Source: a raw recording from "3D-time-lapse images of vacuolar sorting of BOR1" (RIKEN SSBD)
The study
BOR1 is a plasma-membrane borate exporter of Arabidopsis roots whose handling by the cell depends on boron supply. The authors ask whether the adaptor complexes AP-3 and AP-4 take part in its sorting to the vacuole, by imaging BOR1-GFP in root epidermis of wild-type controls and of ap3 and ap4 subunit mutants.

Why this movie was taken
It is one of a set of comparable series across genotypes. This 4-day-old living seedling is ap4m-4, lacking the AP-4 mu subunit. BOR1-GFP is driven by the BOR1 promoter with its 5'UTR, which mediates boron-dependent translational repression. It was grown on 0.5 µM boric acid and moved to 100 µM at time 0, before the first frame. Left: BOR1-GFP, grey. Right: same field, BOR1-GFP green, membrane/endocytosis dye magenta (FM4-64, inferred; staining time unknown). Single confocal plane, 23 °C; each panel is 160 µm wide. Nine frames: 3, 15, 30, 45, 60, 75, 90, 105, 120 min (nominal); frames 6 and 8 (75, 105 min) are black placeholders. Snapshots were refocused and are not aligned, so puncta cannot be followed. Laser and gain were constant; contrast is fixed, without bleach correction. Brightness is not comparable between movies.

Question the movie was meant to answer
In an AP-4 mu mutant, where is BOR1-GFP in root epidermal cells after the shift to high boron, and does its distribution or intensity change over two hours?

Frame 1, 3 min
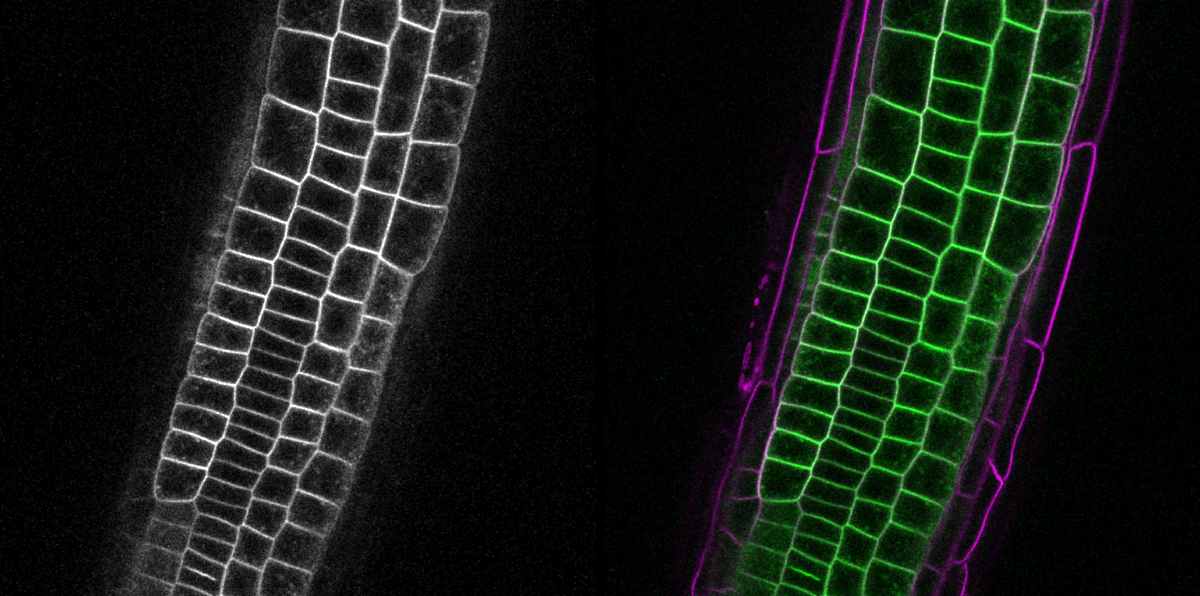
BOR1 exports borate across the plasma membrane of root cells. When boron is scarce it helps move this nutrient inward toward the xylem. Earlier work shows that a higher boron supply triggers BOR1 ubiquitination, endocytosis and delivery through multivesicular endosomes to the vacuole for degradation, while translational repression through the 5'UTR needs still higher boron (PMC8136889). AP-4 is an adaptor complex of the trans-Golgi network, found in its vacuolar-trafficking zone (PMC9402974). This seedling lacks its mu subunit, so the series tests whether BOR1 can still leave the membrane and reach the vacuole.

Three minutes after the shift, the root still looks as it would under low boron: BOR1-GFP outlines nearly every epidermal cell, from the short meristematic cells to the larger ones farther from the tip. AP-4 mu is therefore not essential for BOR1 to reach the plasma membrane. The transporter is two to three times stronger on the walls between neighbours than on the outer faces of the flanking cells. That fits BOR1's known inward polarity but does not show it, because a shared wall carries two membranes. The overlying lateral root cap cells show the membrane dye with little BOR1.

Inside the cells there is only faint haze and a few small puncta, probably endosomes or trans-Golgi network carrying newly made or recycling BOR1. No vacuolar filling is evident, leaving a mostly plasma-membrane starting point.

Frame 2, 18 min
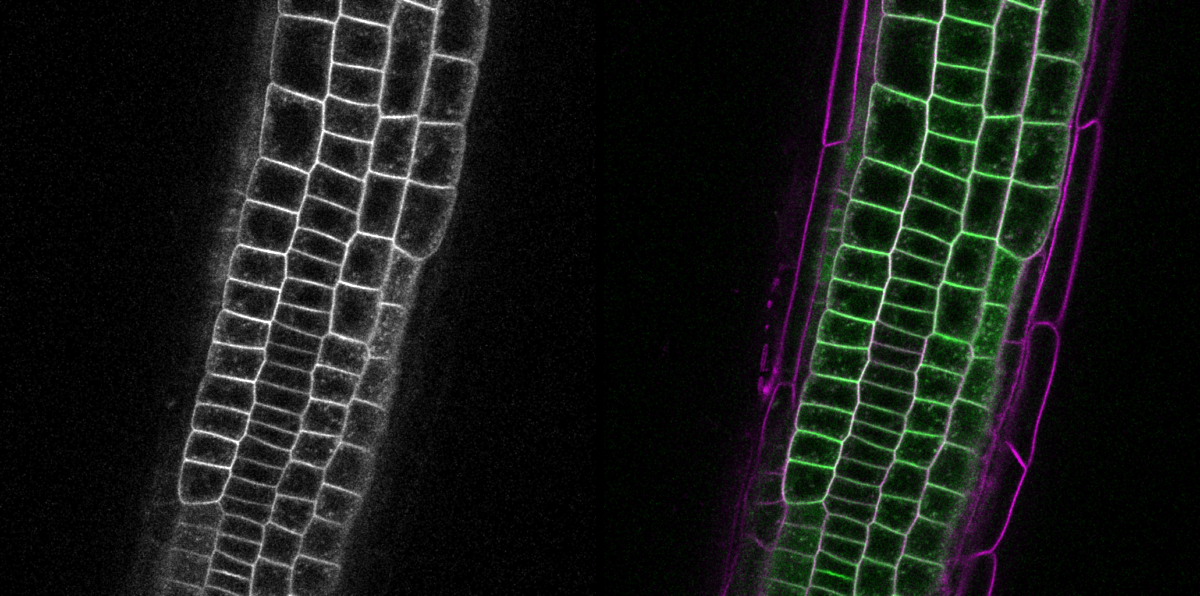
The epidermal cells now seem to be taking BOR1 in from the plasma membrane. By this second time point, BOR1-GFP puncta are modestly more numerous and distinct in the cytoplasm, by roughly a quarter to two fifths. The gain is uneven and not confined to the meristem: one file of short cells gains clearly, while other short cells hardly change and several larger cells farther from the tip gain too. About two thirds of the puncta also carry the membrane dye. Because the dye enters by endocytosis, these are probably trans-Golgi network/early endosomes or later multivesicular endosomes, though newly made BOR1 could contribute. If so, AP-4 mu is not needed for this first step, as expected for an adaptor that acts at the trans-Golgi network rather than at the cell surface.

Most BOR1 still outlines the cells, perhaps 8% more weakly, but refocusing or bleaching could explain that small drop. The dye has become stronger on the inner walls as it spreads into the tissue, so the changed balance between the two signals there need not mean BOR1 loss. The vacuoles show no clear filling, so delivery to them is not yet evident.

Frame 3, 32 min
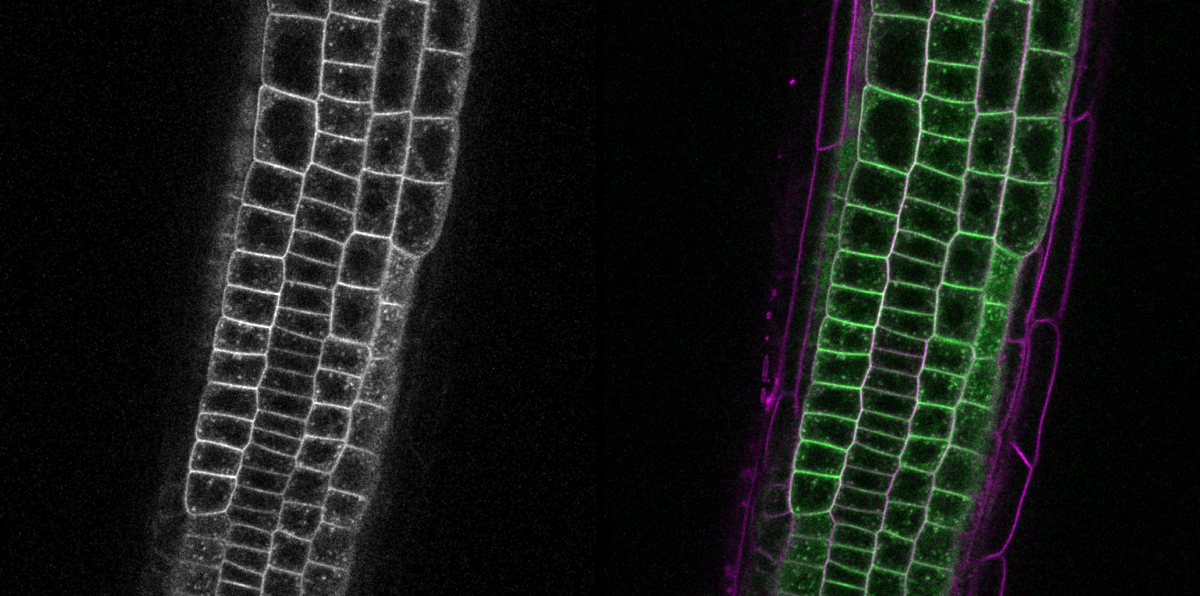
The epidermal cells keep shifting BOR1 from the plasma membrane into endosomes. BOR1-GFP puncta are now brighter and more numerous in most files, including the larger cells farther from the tip, while the cell outlines look somewhat dimmer. Loss from the surface alone could reflect bleaching or focus, but bleaching cannot brighten the puncta, so the two changes together favour net internalisation. A different focal depth could still add some puncta.

The dye still marks about two thirds of the BOR1 puncta, as at 18 min, and nearly every bright dye punctum also contains BOR1. The transporter and the bulk of endocytosed membrane therefore still share compartments, as expected at the trans-Golgi network/early endosome. The remaining third look BOR1-rich with little dye. They may be multivesicular endosomes holding concentrated BOR1, or trans-Golgi network carrying newly made protein; without a compartment marker these cannot be separated.

In the larger cells, the puncta sit in the cytoplasm around dark centres, which are vacuole or nucleus. BOR1 has therefore not visibly filled the vacuoles, so the mutant's ability to complete that last step remains untested.

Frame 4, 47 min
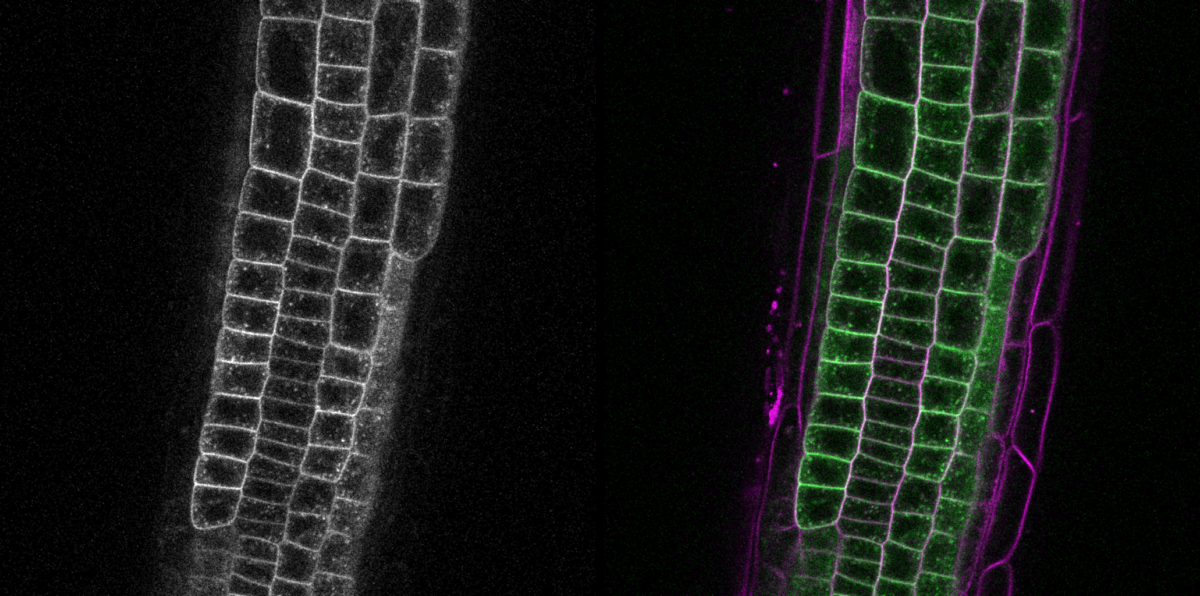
The epidermal cells continue to move BOR1 from the plasma membrane into cytoplasmic puncta, more gradually than before. The outlines are nearly a tenth dimmer than at 32 min, and in cells seen at both times the puncta are up by perhaps a quarter. Uptake therefore still seems to outpace clearance from endosomes, although a rise this small could partly come from refocusing.

The puncta remain small and scattered, without large clusters, so losing AP-4 mu has not caused an obvious pile-up of BOR1 in swollen compartments. Dark centres persist in the larger cells. That does not rule out vacuolar delivery, because GFP is relatively stable in plant vacuoles only without light (PMC8136889).

The file of very short cells began with less BOR1 on its cross walls and has since lost more: about a third since 3 min, against a tenth to a fifth in the short cells on either side. The dye on those walls has meanwhile risen, so poor focus alone does not explain it. Lower expression may set the starting level, but these cells also seem to remove BOR1 faster, or to replace less of it.

One outer cell, probably lateral root cap, has filled with dye, which suggests its membrane has become leaky.

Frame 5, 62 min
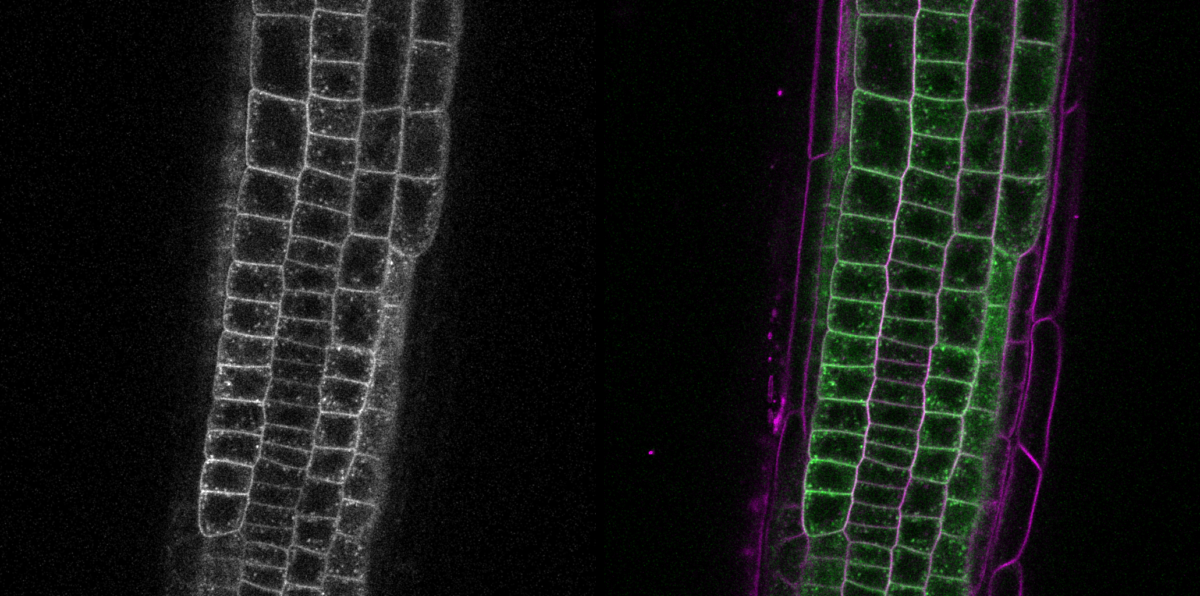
The epidermal cells appear to keep drawing down the BOR1 at their plasma membrane while still holding it in endosomes. Cell outlines are about a sixth dimmer than at 47 min, in larger and short cells alike, yet puncta are almost as numerous as before and are bright in some short meristematic cells. Bleaching should dim both pools, so the persistent puncta favour continued net internalisation over a stalled uptake, with endosomes now losing BOR1 about as fast as they gain it. The focal plane has shifted and the outlines may have lost some signal that way.

Many puncta lie in the peripheral cytoplasm, close to the membrane. They remain small and separate, so loss of AP-4 mu still produces no obvious swollen or clustered compartments. More than a third of the brighter dye puncta now lack visible BOR1, where few did at 47 min, perhaps the first sign that the transporter is parting from the bulk of endocytosed membrane.

The larger cells keep dark centres, no brighter than at 47 min. A few short cells on one flank look evenly hazy, but they have done so since 3 min because the section grazes their cytoplasm and surface. Vacuolar delivery therefore remains unproven, and a substantial membrane pool persists after an hour.

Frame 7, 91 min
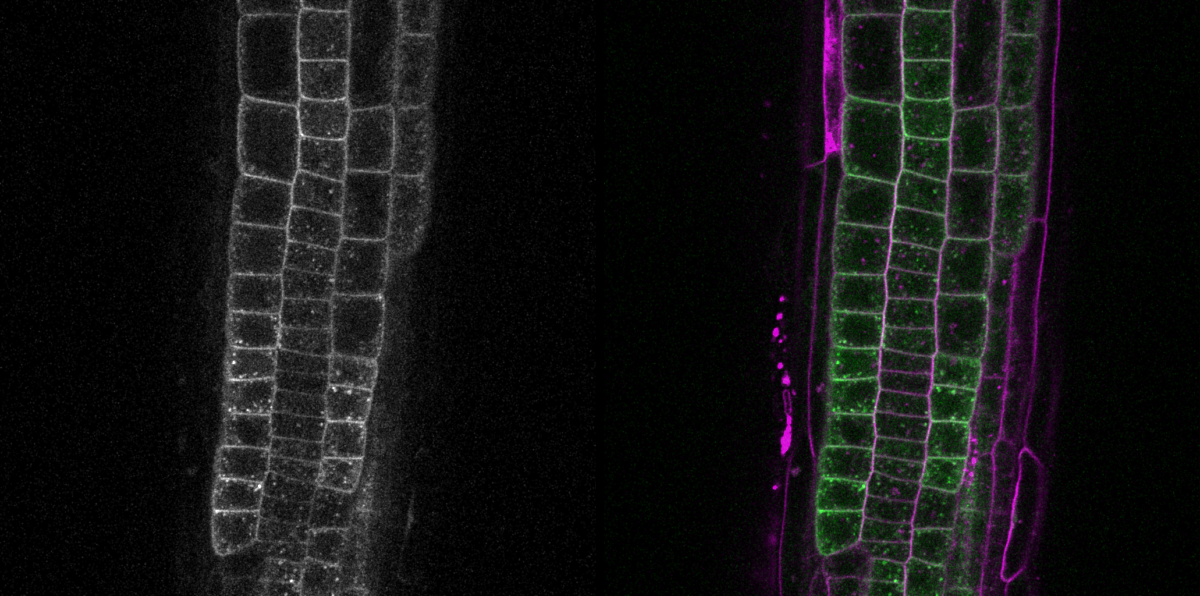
The epidermal cells are now losing BOR1 from endosomes as well as from the plasma membrane. BOR1-GFP puncta are about 30% fewer than at 62 min and the outlines about 20% dimmer, although some short meristematic cells keep bright puncta. Clearance from the endosomes therefore seems to have overtaken uptake, as expected if BOR1 is being passed on for degradation. Over this longer interval, refocusing and bleaching could explain part of the loss.

The endocytosed dye goes the other way. Dye-rich puncta have become more numerous, in the larger cells as well as the central file, and only about a third of them still hold visible BOR1, against nearly two thirds at 62 min. They are probably trans-Golgi network/early endosomes or later compartments loaded by continuing endocytosis. The BOR1-rich puncta could be multivesicular endosomes, so BOR1 may be separating from the bulk membrane route without AP-4 mu. Dimming of BOR1 inside mixed compartments could look similar.

Vacuoles show no filling. The larger cells on one flank look hazier inside, but the haze is grainy with puncta and comes with fainter walls, so the section is probably grazing their peripheral cytoplasm; dark centres persist elsewhere. The outer, probably lateral root cap, cell that had taken up dye is now brightly flooded, suggesting it is leaky or dying.

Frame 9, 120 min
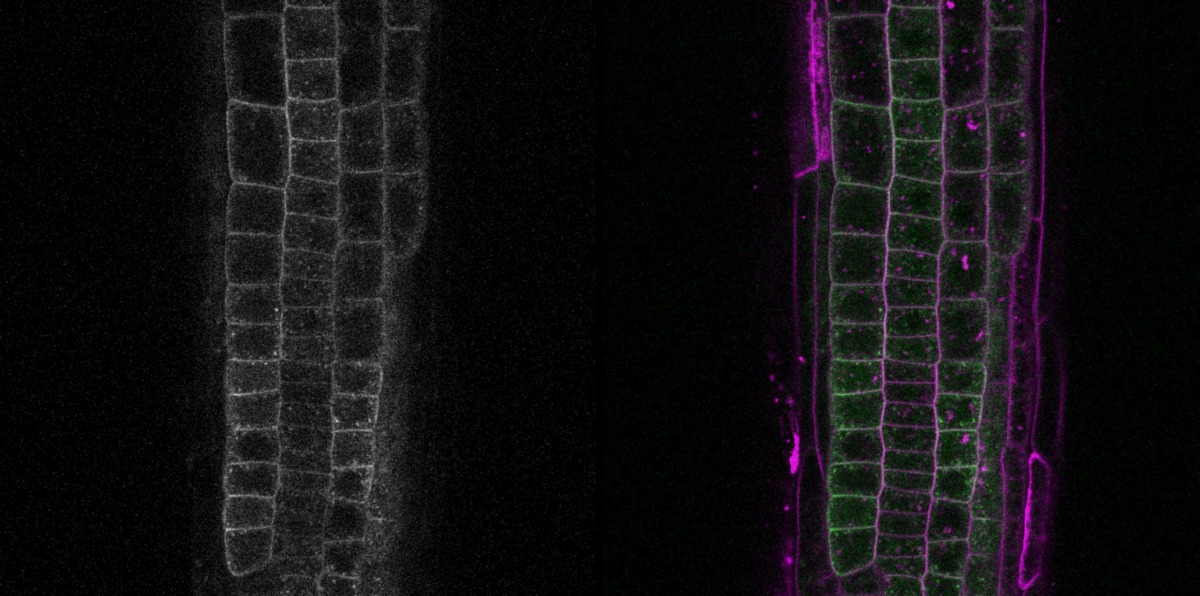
The epidermal cells now hold much less visible BOR1 in both pools. BOR1-GFP outlines are a third dimmer than at 91 min, down to about a third of their strength at 3 min, and the bright puncta of the short meristematic cells are far fewer and weaker. Endosomes are probably passing BOR1 on for degradation faster than the membrane supplies it. Because both pools fall together, bleaching or focus could contribute, but the dye on the same walls has dropped by only about a tenth, and the loss per interval has grown from 7–9% early on to a third, whereas repeated equal exposures should bleach a steady fraction. Most of the loss is therefore likely real.

The endocytic dye does the opposite: its puncta are brighter and fewer than a tenth of them now show BOR1. A few larger cells contain irregular dye-rich bodies about 3–4 µm long with little BOR1. These are probably clustered trans-Golgi network or later endosomes that keep receiving membrane. A similar body appears in a wild-type root at the same time, so they need not reflect AP-4 loss.

Vacuoles still show no BOR1-GFP filling, but light-dependent breakdown of GFP there could hide delivery. After two hours this mutant has redistributed and lost much of its BOR1, yet a clear plasma-membrane pool remains; vacuolar arrival is not demonstrated.

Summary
BOR1 exports borate across the plasma membrane of root cells. In earlier work, raised boron sends it by endocytosis through multivesicular endosomes to the vacuole for degradation; translational repression needs still higher boron (PMC8136889). AP-4 acts at the trans-Golgi network, in its vacuolar-trafficking zone (PMC9402974).

In this AP-4 mu mutant, BOR1-GFP outlined nearly every epidermal cell at 3 min, with only faint haze and few puncta inside. Puncta rose modestly by 18 min, strongly by 32 min and a little more by 47 min while outlines dimmed, which favours net internalisation because bleaching cannot brighten puncta. Puncta held level at 62 min as the outlines kept falling, then declined at 91 and 120 min, when the outlines were at about a third of their starting strength. Most dye puncta held BOR1 up to 47 min, but fewer than a tenth did at 120 min, suggesting separation from the bulk endocytic route, or loss of BOR1 from shared compartments. No vacuolar filling was evident.

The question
Largely answered for distribution and intensity. BOR1-GFP begins mainly at the plasma membrane (3 min), builds up a cytoplasmic punctate pool (peak 47–62 min), and then both pools fall, leaving clear but weak outlines at 120 min. The puncta's identity as endosomes is inferred. The loss is mostly real: it accelerates, unlike bleaching from equal exposures, and the dye on the same walls hardly falls. In two wild-type roots the response runs faster: puncta peak at about 30–45 min and are nearly gone by 90 min, and 13–15% of the outline signal remains at 120 min, against about 35% here and 27–40% in two other AP-4 mutant roots (ap4b-2 and ap4m-3). AP-4 loss therefore probably slows BOR1 removal without blocking it, though each series is a single root. Which step is slowed, surface removal or onward sorting, is not shown. Vacuolar arrival is not demonstrated, and dark centres cannot exclude it because GFP is short-lived in illuminated vacuoles. The 75 and 105 min frames are missing.

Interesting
1. Some larger cells contain irregular, dye-rich bodies 3–4 µm long with little BOR1 at 120 min. They could be clustered trans-Golgi network or later endosomes. A similar body appears in a wild-type root and others in ap4m-3, so long dye loading is a sufficient explanation; whether AP-4 loss makes them commoner needs time-matched loading, counts and compartment markers.

2. The file of very short cells carries less BOR1 on its cross walls from the start and loses it faster: about a third by 47 min, against a tenth to a fifth in the short cells alongside. Farther from the tip, the same file also fades quickly, yet started bright enough to outshine its larger neighbours at 91 min. Hair and non-hair files may differ in BOR1 expression and turnover. I am moderately sure of the pattern, less of its cause. Cell-fate markers and a BOR1 promoter reporter could distinguish these.

3. One outer cell, probably lateral root cap, is already dye-filled at 47 min and brightly flooded by 91 min. It may be undergoing programmed death or have been damaged. Leakiness is likely, its cause unknown; propidium iodide plus a developmental cell-death reporter would help.

